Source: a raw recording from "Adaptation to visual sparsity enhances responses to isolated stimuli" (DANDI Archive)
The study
The authors image genetically targeted neurons of the optic lobe in living, head-fixed flies viewing light and dark patterns, and ask whether and how ON (brightening) and OFF (darkening) pathway neurons adapt to stimulus sparsity, that is, whether contrast changes are rare and isolated or dense.

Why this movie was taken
It is one of many recordings across cell types, not chosen for what it shows. A SPARC-labelled subset of direction-selective T4/T5 neurons expresses GCaMP6f (brighter = more calcium; genotype nSyb-PhiC31, R59E08 SPARC-I-GC6f, R42F06) in a female 2-7 days old. One two-photon plane. Top: fluorescence, background subtracted. Bottom: difference from each pixel's median in this clip (grey none, white brighter, black dimmer). The clip is one minute (0-59.69 s, 195 frames, about 0.31 s each, 4 raw frames averaged), starting 2.7 min into 17 min; times assume 13 frames/s, though the file also carries a conflicting rate of 3. Stimulus identity and timing, scale and orientation are not recorded. Images are smoothed; speckle is photon noise, paired black and white edges may be tissue motion, faint stripes stray stimulus light. No structures are labelled.

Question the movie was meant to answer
Does calcium in the labelled T4/T5 neurons change during visual stimulation, and if so where and when?

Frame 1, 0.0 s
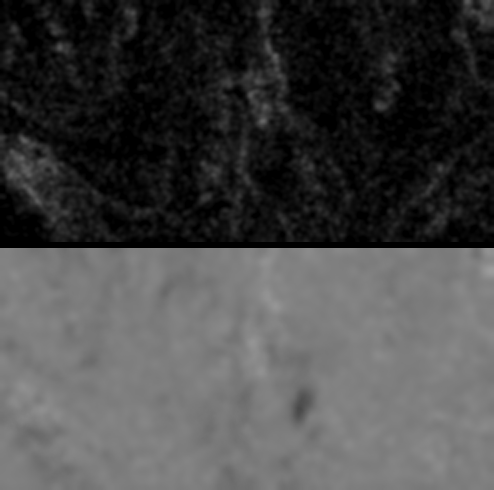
T4 and T5 are the fly's first strongly direction-selective neurons. From other work, T4 dendrites collect ON signals in medulla layer 10 and T5 dendrites collect OFF signals in lobula layer 1. Each cell compares inputs arriving with different delays from neighbouring points in visual space, and its axon ends in one of four lobula plate layers, one per preferred direction. SPARC switches on GCaMP6f in only a random fraction of these cells, so single arbors can stand apart from their neighbours. When a cell depolarises, calcium enters through voltage-gated channels and GCaMP6f brightens, then fades over a few hundred milliseconds or longer. The experiment asks whether rare and dense contrast changes drive such responses differently.

At this moment calcium is low in most labelled processes. Thin neurites and small varicose arbors carry only faint GCaMP6f signal, and most sit near their clip median. A central neurite and the arbor beside it are slightly above theirs, which could be weak activity or a small tissue shift. One compact patch next to this arbor is clearly below its median, so it probably belongs to a terminal or dendrite that is usually more active and is now quiet. T4 cannot be told from T5 here.

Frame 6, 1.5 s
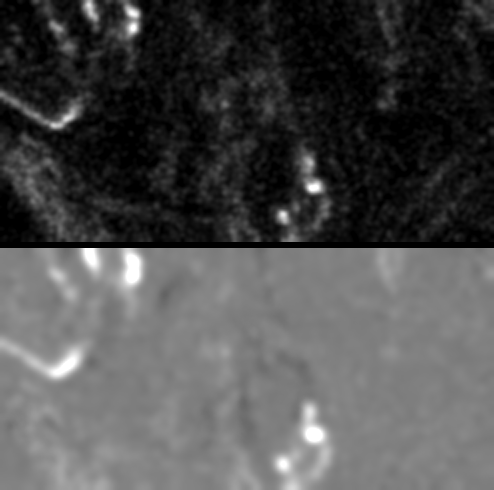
Calcium has risen sharply in a few labelled T4/T5 processes while most of their neighbours stay quiet. The first hint comes at 1.2 s, when a bent neurite and a thin process above it brighten slightly. By 1.5 s that neurite, two compact varicosities beyond it and a separate beaded arbor deeper in the field all carry strong GCaMP6f signal. The arbor's swellings are brightest, probably because calcium channels are concentrated in small boutons or dendritic varicosities.

The arbor's upper part covers the patch that had been below its median, which supports the idea of a usually more active process that was silent. The rises lack paired dark edges, and the thick bundle and central arbor barely change, so tissue motion alone is an unlikely cause. Such selectivity fits cells tuned to particular places, directions or contrast signs. The staggered start could reflect a stimulus crossing their receptive fields, but its timing is unknown.

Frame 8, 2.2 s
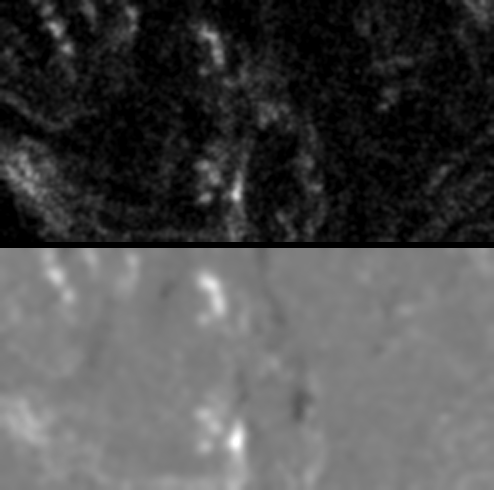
Calcium activity has passed from one set of labelled T4/T5 processes to another. The bent neurite falls fastest, losing about two thirds of its rise by 1.8 s. The two varicosities beyond it and the deeper beaded arbor fade more gradually and are dim by 2.2 s. Such decay probably reflects calcium extrusion and GCaMP6f unbinding after drive has ended. A beaded process beside the varicosities, only weakly active at 1.5 s, goes the other way and starts to rise again by 2.2 s.

Meanwhile, a curved process farther along the field starts to brighten at 1.8 s and is strong at 2.2 s, when a short stretch of neurite below the central arbor and the small varicosities beside it also light up. This handover would fit a stimulus driving cells with different receptive fields or preferred directions in turn, but the order alone cannot show motion tuning. The thick bundle brightens too, so a small focus shift might contribute.

The dark patch returns beside the arbor's fading upper part. The tissue moves sideways by no more than about a pixel, so low calcium or a change of focus explains the patch better than sideways displacement.

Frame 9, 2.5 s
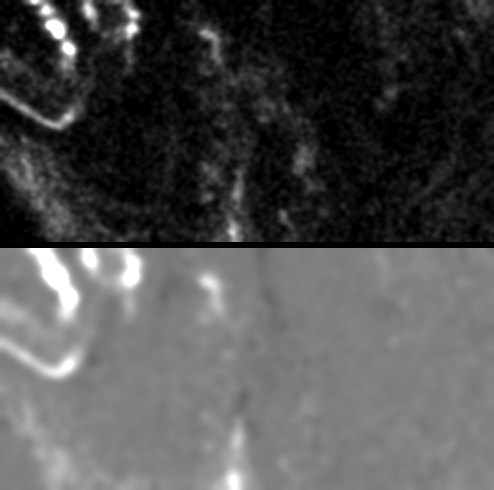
The bent neurite and its two varicosities are driven again about a second after their first surge, before they have cleared their calcium. Their GCaMP6f signal, still fading at 2.2 s, climbs back within about 0.3 s to roughly its 1.5 s level, and the bent neurite lights up along its length as a hook. The beaded process beside them responds far more strongly than before: weak at 1.5 s, it now rises about sevenfold higher. It had begun to brighten at 2.2 s while its neighbours were still falling, so it probably belongs to a different cell. These processes brighten in place without matching dark edges, so calcium entry explains this better than tissue motion. The swellings outshine the thin neurite, again consistent with more channels or more indicator volume in varicosities.

The small central varicosities fade at once, whereas the curved process holds its level, so its drive or its calcium lasts longer. Along the neurite below the central arbor the brightest stretch moves farther down the process. That could be another cell's neurite, uneven calcium or a focus change, and is too little to call propagation.

The dark patch beside the deeper arbor has returned to near its median. Repeated drive fits a recurring contrast change, but the stimulus is unknown.

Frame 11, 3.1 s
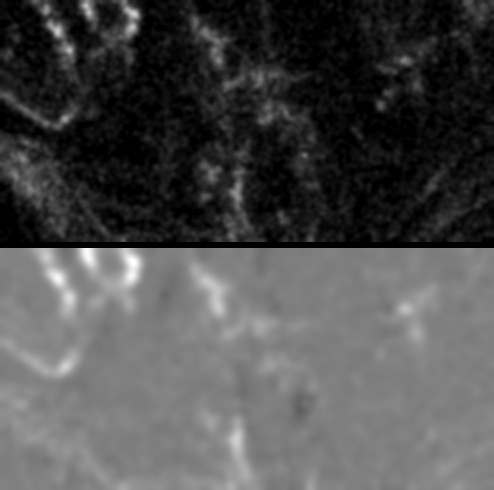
The strongly driven T4/T5 processes are now recovering, but not in step. The beaded process is already dimmer at 2.8 s and keeps less than a third of its rise by 3.1 s. The hooked neurite holds its level at 2.8 s while its two varicose neighbours climb to their peak, and all of these then fall together by 3.1 s. Calcium is probably being cleared after drive ended, with the hook and its neighbours driven slightly later or longer than the beads. As they dim, the two neighbours appear to join in a loop with fine branches, so they may be one arbor rather than two separate processes, and the hook's shared timing suggests that it belongs with them.

Beyond the central arbor, a small branched group brightens weakly at 2.8 s and more clearly at 3.1 s. This could be the next cell to respond, but it is far weaker than the last surge. The central arbor's modest brightening comes as the dark patch beside the deeper arbor returns, and the curved process changes outline from frame to frame, so slight focus drift probably contributes there.

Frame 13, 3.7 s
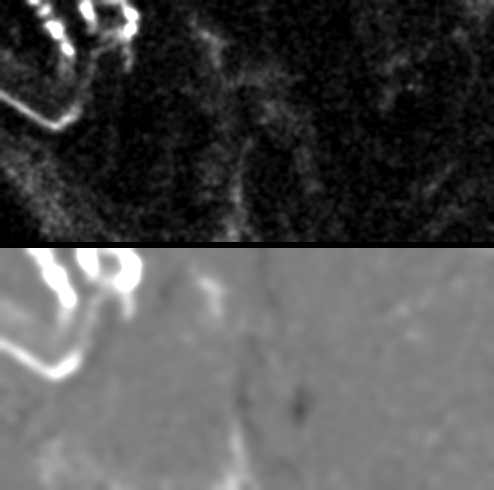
The same T4/T5 processes are driven again before fully recovering, and this time they separate clearly into two units. The beaded process fires first: its GCaMP6f signal surges at 3.4 s while the hook stays at its dimmed level and the loop is still falling. Those two then surge together by 3.7 s, as the beaded process holds high. A thin link now joins hook to loop, so they are probably one cell, its neurite leading into a varicose arbor. This is their third surge, after 1.5 s and 2.5–2.8 s.

The roughly 0.3 s lag fits neighbouring cells with offset receptive fields or different tuning, and the beaded process also rose early and faded first last time. Repeated drive at intervals of about a second could come from a recurring contrast change, though the stimulus is unknown.

Elsewhere, the curved process toward the central arbor brightens only briefly at 3.4 s, and the far branched group fades without building a strong response.

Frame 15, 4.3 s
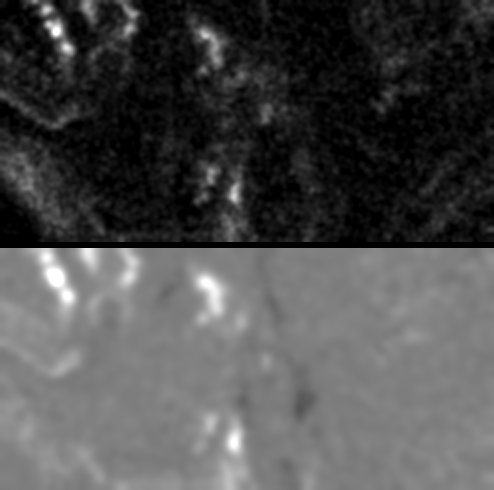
Calcium drive is passing from the hook-and-loop cell to processes nearer the central arbor. The hook and loop dim together, modestly by 4.0 s and strongly by 4.3 s, which supports their being one cell. Little signal remains in the thin hook while the loop's swellings stay visible. Both have lost a similar share of their peak, so the difference mainly reflects how much brighter the swellings were, perhaps because they hold more calcium or indicator.

The beaded process again fades first, by 4.0 s, but its beads are somewhat brighter at 4.3 s while the loop keeps falling. This may be a weaker drive of an independent cell or the start of another surge. A brief focus shift could mimic it, since the curved process toward the central arbor also changes outline at 4.0 s.

That curved process, a stretch of the neurite below the central arbor and the small varicosities beside it then brighten together at 4.3 s. The last two also lit up at 2.2 s, but the neurite stretch has stayed above its median and brightened at 3.4–3.7 s as well. A stimulus rhythm cannot be read from them.

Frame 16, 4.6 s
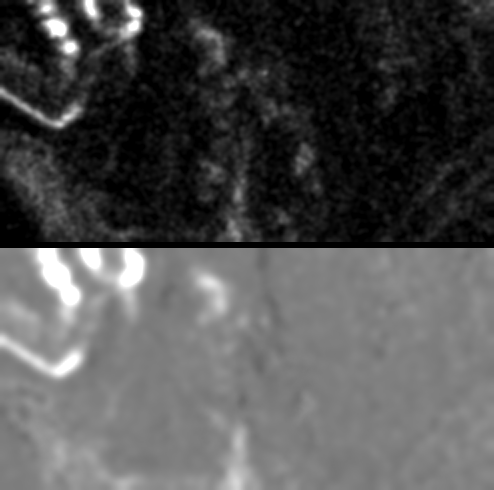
The hook-and-loop cell is driven a fourth time and the beaded process again with it, before either has cleared the calcium from the last response. The beads had begun to rise at 4.3 s while the loop was still falling, and now both cells surge within one 0.3 s step. That makes the beads' earlier rise probably the leading edge of this response. The beaded process also started early at 2.2 and 3.4 s, so a small, repeatable offset in receptive field or tuning is plausible.

The hook brightens along its length together with the loop, and a faint link between them shows again, supporting a single cell. Surges near 1.5, 2.5–2.8, 3.7 and 4.6 s suggest drive about once per second, perhaps from a repeating contrast change, though the stimulus is unknown. The hook reaches much the same peak each time, so its response shows no clear decline over these three seconds.

Meanwhile the curved process and small central varicosities dim, so calcium there is out of step with these two cells. The patch beside the deeper arbor has returned to near its median.

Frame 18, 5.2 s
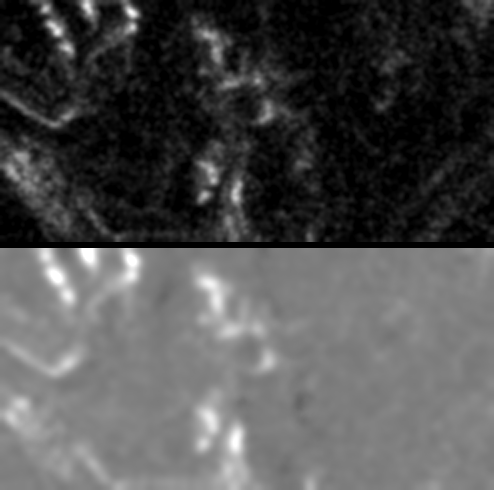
The beaded T4/T5 process and the hook-and-loop cell are recovering from their latest drive while calcium appears to rise in processes around the central arbor. The beads again fade first, dimming by 4.9 s while the loop holds near its peak. The hook and loop then lose much of their GCaMP6f signal by 5.2 s, repeating the earlier order. A thin branch running from the loop toward the hook's tip stays visible as they dim, further supporting one cell.

By 5.2 s the small varicosities below the central arbor, the neurite stretch beside them and branches at the central arbor's edge brighten within one 0.3 s step, whereas the curved process was already bright at 4.9 s. The small varicosities had risen weakly at 4.3 s and now rise much higher, so these processes may be driven again, out of step with the other two cells. However, the thick bundle brightens in the same step, so a focus shift probably contributes.

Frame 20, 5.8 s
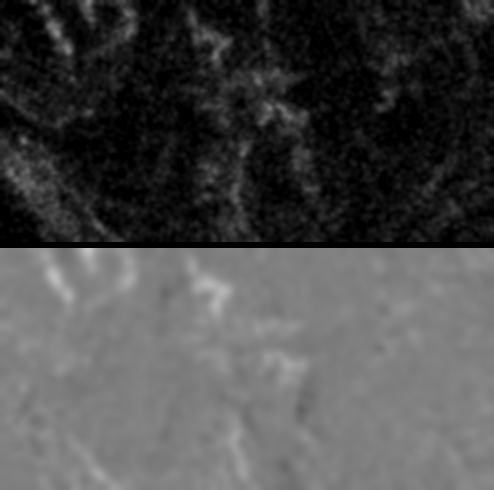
The labelled T4/T5 cells are settling toward low calcium, and the next drive of the beaded process and the hook-and-loop cell has not come. The hook and loop had surged four times about a second apart, so another was due near 5.6 s. Instead the loop and hook keep fading, while the beads hold until 5.5 s and then drop sharply by 5.8 s. That pause could be a weak extra drive of the beaded cell alone. The missing surge suggests that the contrast change stopped or changed, or that these cells no longer respond to it; the last surge was no weaker than the first, and without stimulus timing, adaptation cannot be inferred.

The curved process stays bright through 5.5 s before dimming, consistent with a longer calcium response or drive. The small varicosities below the central arbor lose most of their rise within one step, while the thick bundle and the neurite stretch beside them fall over two. Their joint rise at 5.2 s therefore probably includes a focus shift, but need not be only that. The dark patch beside the deeper arbor persists.

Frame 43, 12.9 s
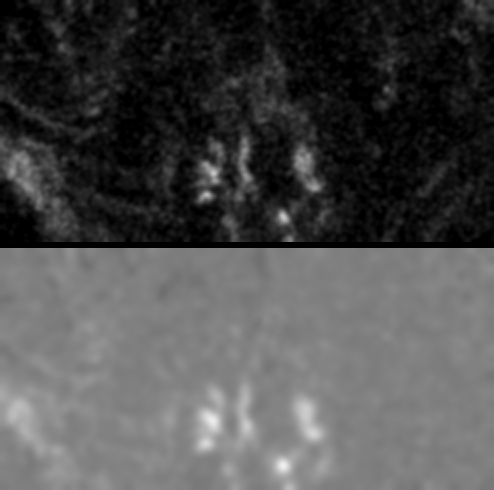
Calcium drive has moved from the beaded and hook-and-loop cells to the deeper arbor, which is then driven repeatedly. The first two cells are quiet by 7.1 s and stay quiet, so their repeated drive has ended or become ineffective.

The deeper arbor's main swelling brightens at 8.0 s, and a second swelling beside it and a compact bead beyond join by 8.3 s. They remain bright through 8.9 s and the swellings are low by 10.5 s, while the central neurite and its arbor brighten weakly at 10.2 s. The main swelling then surges at 11.4 s, dims by 11.7 s and surges again at 12.3–12.6 s. It lies where the dark patch was, so that patch is probably a frequently active process seen when its calcium is low. Sideways shifts stay within about a pixel, although a change of focus could dim it too.

At 12.9 s the bead strengthens, and the small arbor and an elongated process just below the central arbor brighten. The thick bundle rises in the same step, so focus drift may add to this last group, but it rose little with the deeper arbor's earlier surges.

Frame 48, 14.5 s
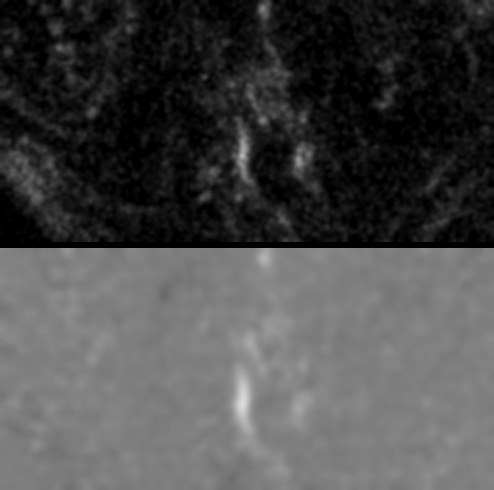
Calcium drive passes from the deeper arbor to the elongated process below the central arbor, with a brief quiet spell between. The small arbor loses about half its signal by 13.2 s and the rest by 13.5 s, while the compact bead is brightest at 13.2 s and dims by 13.5 s. The deeper arbor's main swelling surges at 13.5 s, as its neighbours dim and the thick bundle stays low, so it was probably driven again independently. It drops steeply by 13.8 s and nears its median by 14.2 s, fast enough that slight defocus may add to calcium clearance.

At 14.5 s the elongated process, already slightly raised, brightens along its length within one step, while the small arbor and thick bundle stay low. Without matching dark edges, this favours calcium entry into one process. The central neurite and its arbor brighten weakly in the same step, as they did at 13.2 s, so these may be weakly driven too, or a recurring focus shift may contribute.

The small arbor and bundle faded together, making focus drift a likelier part of their 12.9 s rise. No clear dark patch accompanies the deeper arbor's quiet, which leaves it near its usual level.

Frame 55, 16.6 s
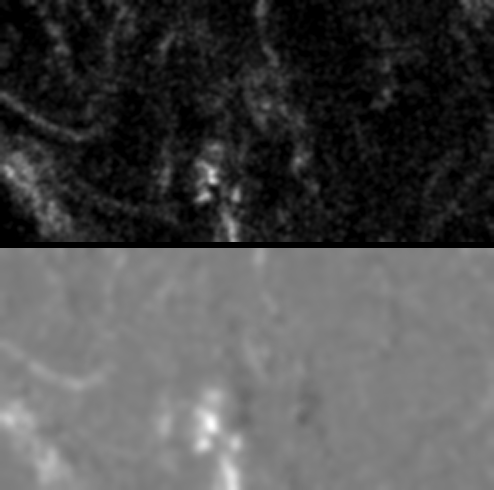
The elongated process recovers from its drive, and then processes around it appear to be driven. Its GCaMP6f signal declines steadily from 14.8 s and is near median by 15.7 s. This gradual decay supports a calcium response over the focus shift considered at 14.5 s. The central arbor and the neurite leading into it peak weakly by 14.8 s and fade alongside it, followed at 16.0 s by a branch at the arbor's edge and the deeper arbor's main swelling, possibly another weak drive.

At 16.6 s the small arbor's swellings and a neurite stretch beneath them brighten strongly within one step, having been barely visible at 16.3 s. The thick bundle and a distant thin curved process also brighten, while the elongated process and the deeper arbor's main swelling dip below their medians. Such scattered, simultaneous changes point to a focus shift. The small arbor, however, rises further than its usual covariation with the bundle predicts, so calcium entry probably adds to the shift, though the response's true size is uncertain.

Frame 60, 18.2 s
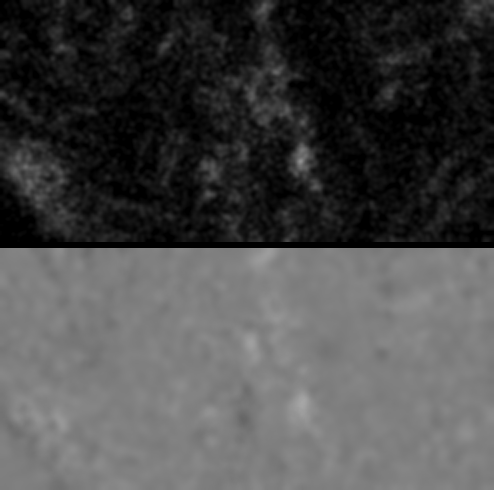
The small arbor recovers from its drive while calcium rises again in the deeper arbor's main swelling. The small arbor's swellings and the neurite beneath them lose GCaMP6f signal gradually, remaining visible through 17.2 s and, after a small rebound at 17.8 s, nearing their medians by 18.2 s. That slow decay favours calcium entry at 16.6 s. In contrast, the distant curved process and most of the thick bundle's rise are gone by 16.9 s, so a brief focus shift explains those better.

The main swelling, dim at 16.6 s and still slightly low at 16.9 s, brightens within one step at 17.2 s, with a curved extension toward the central arbor. It dims at 17.5 s, partly recovers as a compact swelling at 17.8 s and weakens by 18.2 s. Both rises are probably calcium entry, since no matching dark edge appears and the thick bundle hardly changes. The extension is missing from the second, so a slightly different focus, or a neighbouring process active only the first time, may contribute.

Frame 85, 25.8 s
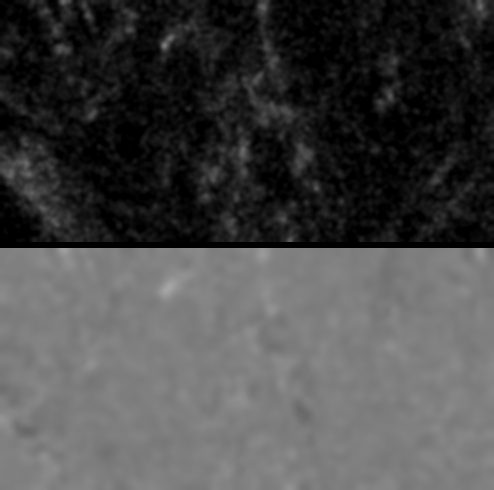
Calcium drive moves from the elongated process to the central neurite and its arbor, and then most labelled T4/T5 processes quieten. The elongated process, last strongly active at 14.5 s, starts to rise at 18.8 s, is the brightest structure at 19.4 s and fades over about a second. Its slow decay favours calcium entry, although the thin distant process near the thick bundle appears at 18.8–19.4 s, so a focus shift may add to the rise.

The central neurite brightens by 19.7 s, peaks at 20.0 s and stays raised until 24.0 s with a second rise at 21.5 s, suggesting sustained or repeated drive. At 21.5–22.2 s the strands of the central arbor brighten with it in continuity, supporting one cell whose neurite feeds that arbor. The arbor fades first, and both are near their medians by 24.6 s.

The neurite beneath the small arbor brightens at 20.3 s together with the bundle, so part of that may be focus. The compact bead beyond is active at 23.1 and 24.9 s, and the deeper arbor's main swelling at 25.2 s. At 25.8 s only a small bent process away from the arbor clearly rises.

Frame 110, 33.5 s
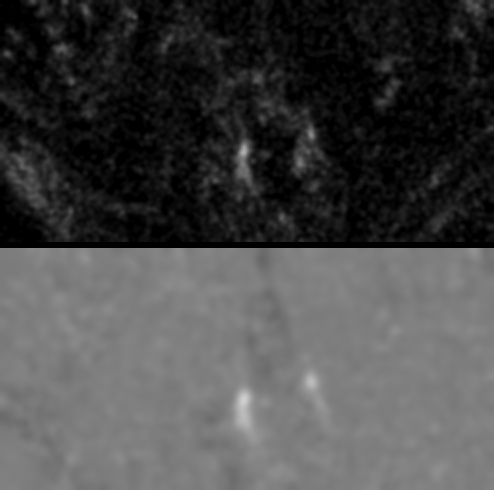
Calcium activity continues as brief, separate responses, ending in a strong one in the elongated process. That process brightens at 26.8 s, and the compact bead beyond it at 27.1 s, when the small bent process away from the arbor is still active. At 27.7–28.3 s the deeper arbor's main swelling is brightest instead. At 29.2 s the small arbor and central neurite brighten together while the main swelling dips; the thick bundle changes little, so the small arbor's rise is probably calcium more than focus. The elongated process rises weakly at 29.8–30.5 s and is then low until 33.5 s, when it surges with a bead and thin tail beside the main swelling. The swelling stays near its median, so bead and tail probably belong to a different process, perhaps another cell.

The surge has no equally strong dark edge and is still fading at 33.8 s, favouring calcium entry. The central neurite is below its median at 33.5 s, but it already was at 33.2 s and was not during the 27.1 s response. It therefore shows no consistent link with the elongated process, and inhibition need not be invoked.

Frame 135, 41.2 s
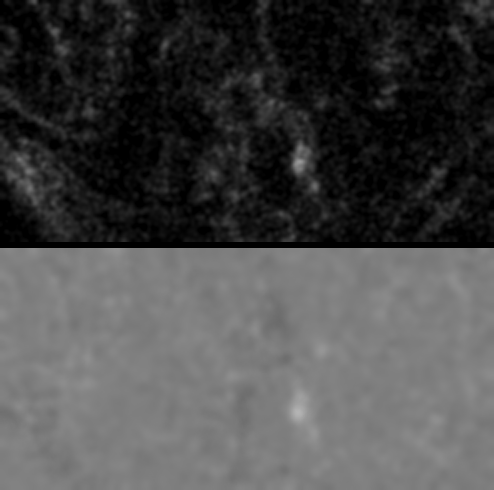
Calcium drive recurs in the elongated process and then appears in the deeper arbor's main swelling, on either side of a field-wide quiet spell. The elongated process and its companion bead decline to near their medians by 34.8 s. At 37.5 s the process brightens again without a comparable rise in bead or tail, supporting separate cells. The short bent process away from the central arbor is active at 34.8 and 37.5 s, but not at 36.0 s, so it is not simply tracking the elongated process.

The main swelling dips briefly at 35.4 and 36.3 s, then stays low from 38.2 to 40.0 s. The central neurite, central arbor, elongated process and compact bead all reach some of their lowest levels in this longer spell. The dip is therefore not specific to the swelling. Drive may have been low everywhere, or tissue may have left the focal plane; sideways displacement is too small to explain it.

The swelling rebounds within one step at 40.3 s, the elongated process brightens at 40.6 s as it falls, and the swelling rises again at 41.2 s. Such alternation could be separate cells, shifting focus or both.

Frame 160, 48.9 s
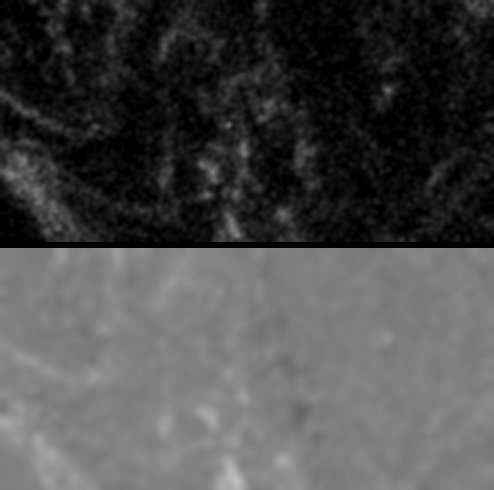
The deeper arbor's main swelling is driven in brief, repeated pulses while other labelled T4/T5 processes change modestly. The swelling is at or slightly below its median at 42.5 s, brightens at 43.1 s with a thin tail, dips by 44.0 s, and brightens again at 44.6 s together with the elongated process across the gap. Its strongest response comes at 45.5 s, when its neighbours and the thick bundle stay near their medians, which favours calcium entry over focus. Weaker brightening follows up to 47.1 s.

The small arbor rises alone at 42.8 s, probably a weak local response. At 44.9 s the thick bundle, the thin curved process above it, the small arbor and a central arbor strand brighten together. Most recur more weakly at 48.9 s, with a neurite segment and bead beneath the small arbor. Such widespread change looks more like focus shift than one cell's tuned response, though broad drive cannot be excluded.

The swelling is below its median at 47.7 and 48.9 s, but above it at 48.6 s. These are single-frame fluctuations rather than a sustained quiet spell.

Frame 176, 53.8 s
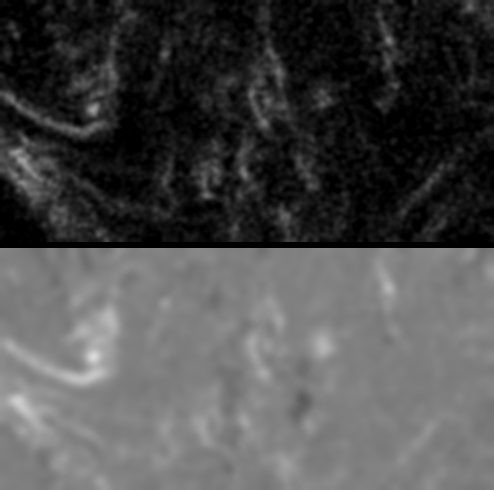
Calcium drive returns to the deeper arbor's swellings and to the elongated process, while a wider brightening elsewhere looks largely like changing focus. The main swelling is below its median at 49.8 s, near it at 50.5 s, then surges at 51.4 s while the central strands stay near or below theirs. It stays above its median until 53.2 s but flickers, and a second swelling beside it is brighter at 52.3 and 53.2 s. At 53.5 s the elongated process brightens as the main swelling falls back, and by 53.8 s the swelling dips.

The thin curved process above the bundle comes and goes, strong at 50.5–50.8, 52.3–52.6 and 53.8 s but fainter between. At 52.3 and 53.8 s the central arbor strands also sharpen, so tissue probably moves through the focal plane. The bead and patch inside its bend follow a different course. They are bright at 52.0 and 53.2 s, when the curve is faint, and again at 53.8 s with the curve clear. A local calcium rise there is likely, though an opposite focal depth could mimic part of it.

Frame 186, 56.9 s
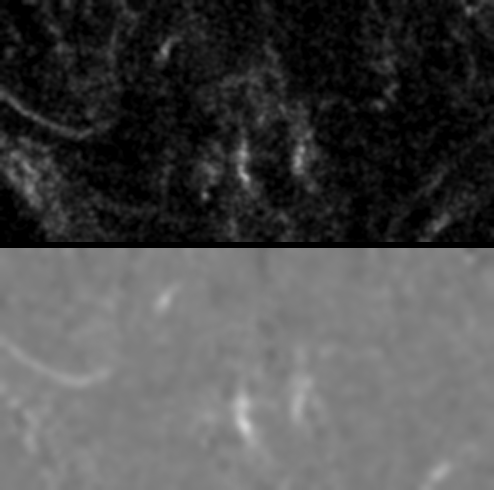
Calcium drive passes from the deeper arbor's swellings to the elongated process. The main swelling is back above its median at 54.2 s and surges at 54.8 s together with the second swelling beside it, in one of the strongest responses since the opening seconds. By 55.4 s it is near its median while the elongated process is strong, peaking at 55.7 s and fading through 56.0 s. These staggered, local rises fit separate cells with different receptive fields or tuning. At 56.3 s the small arbor brightens instead, but the thick bundle and the curved process rise in the same step, so this is probably mostly a focus shift. The elongated process and the main swelling brighten again at 56.9 s as the bundle falls back.

The main swelling dips at 55.7–56.3 s, when the central strands are sharp, and recovers at 56.9 s, when they blur. Those changes are therefore less secure than the 54.8 s surge, which came with the strands still visible.

The bead and patch inside the curved process's bend reach their brightest at 55.7 s while the curve is dim, then have faded at 56.9 s with the curve still faintly visible. This strengthens the local calcium rise suggested at 53.8 s.

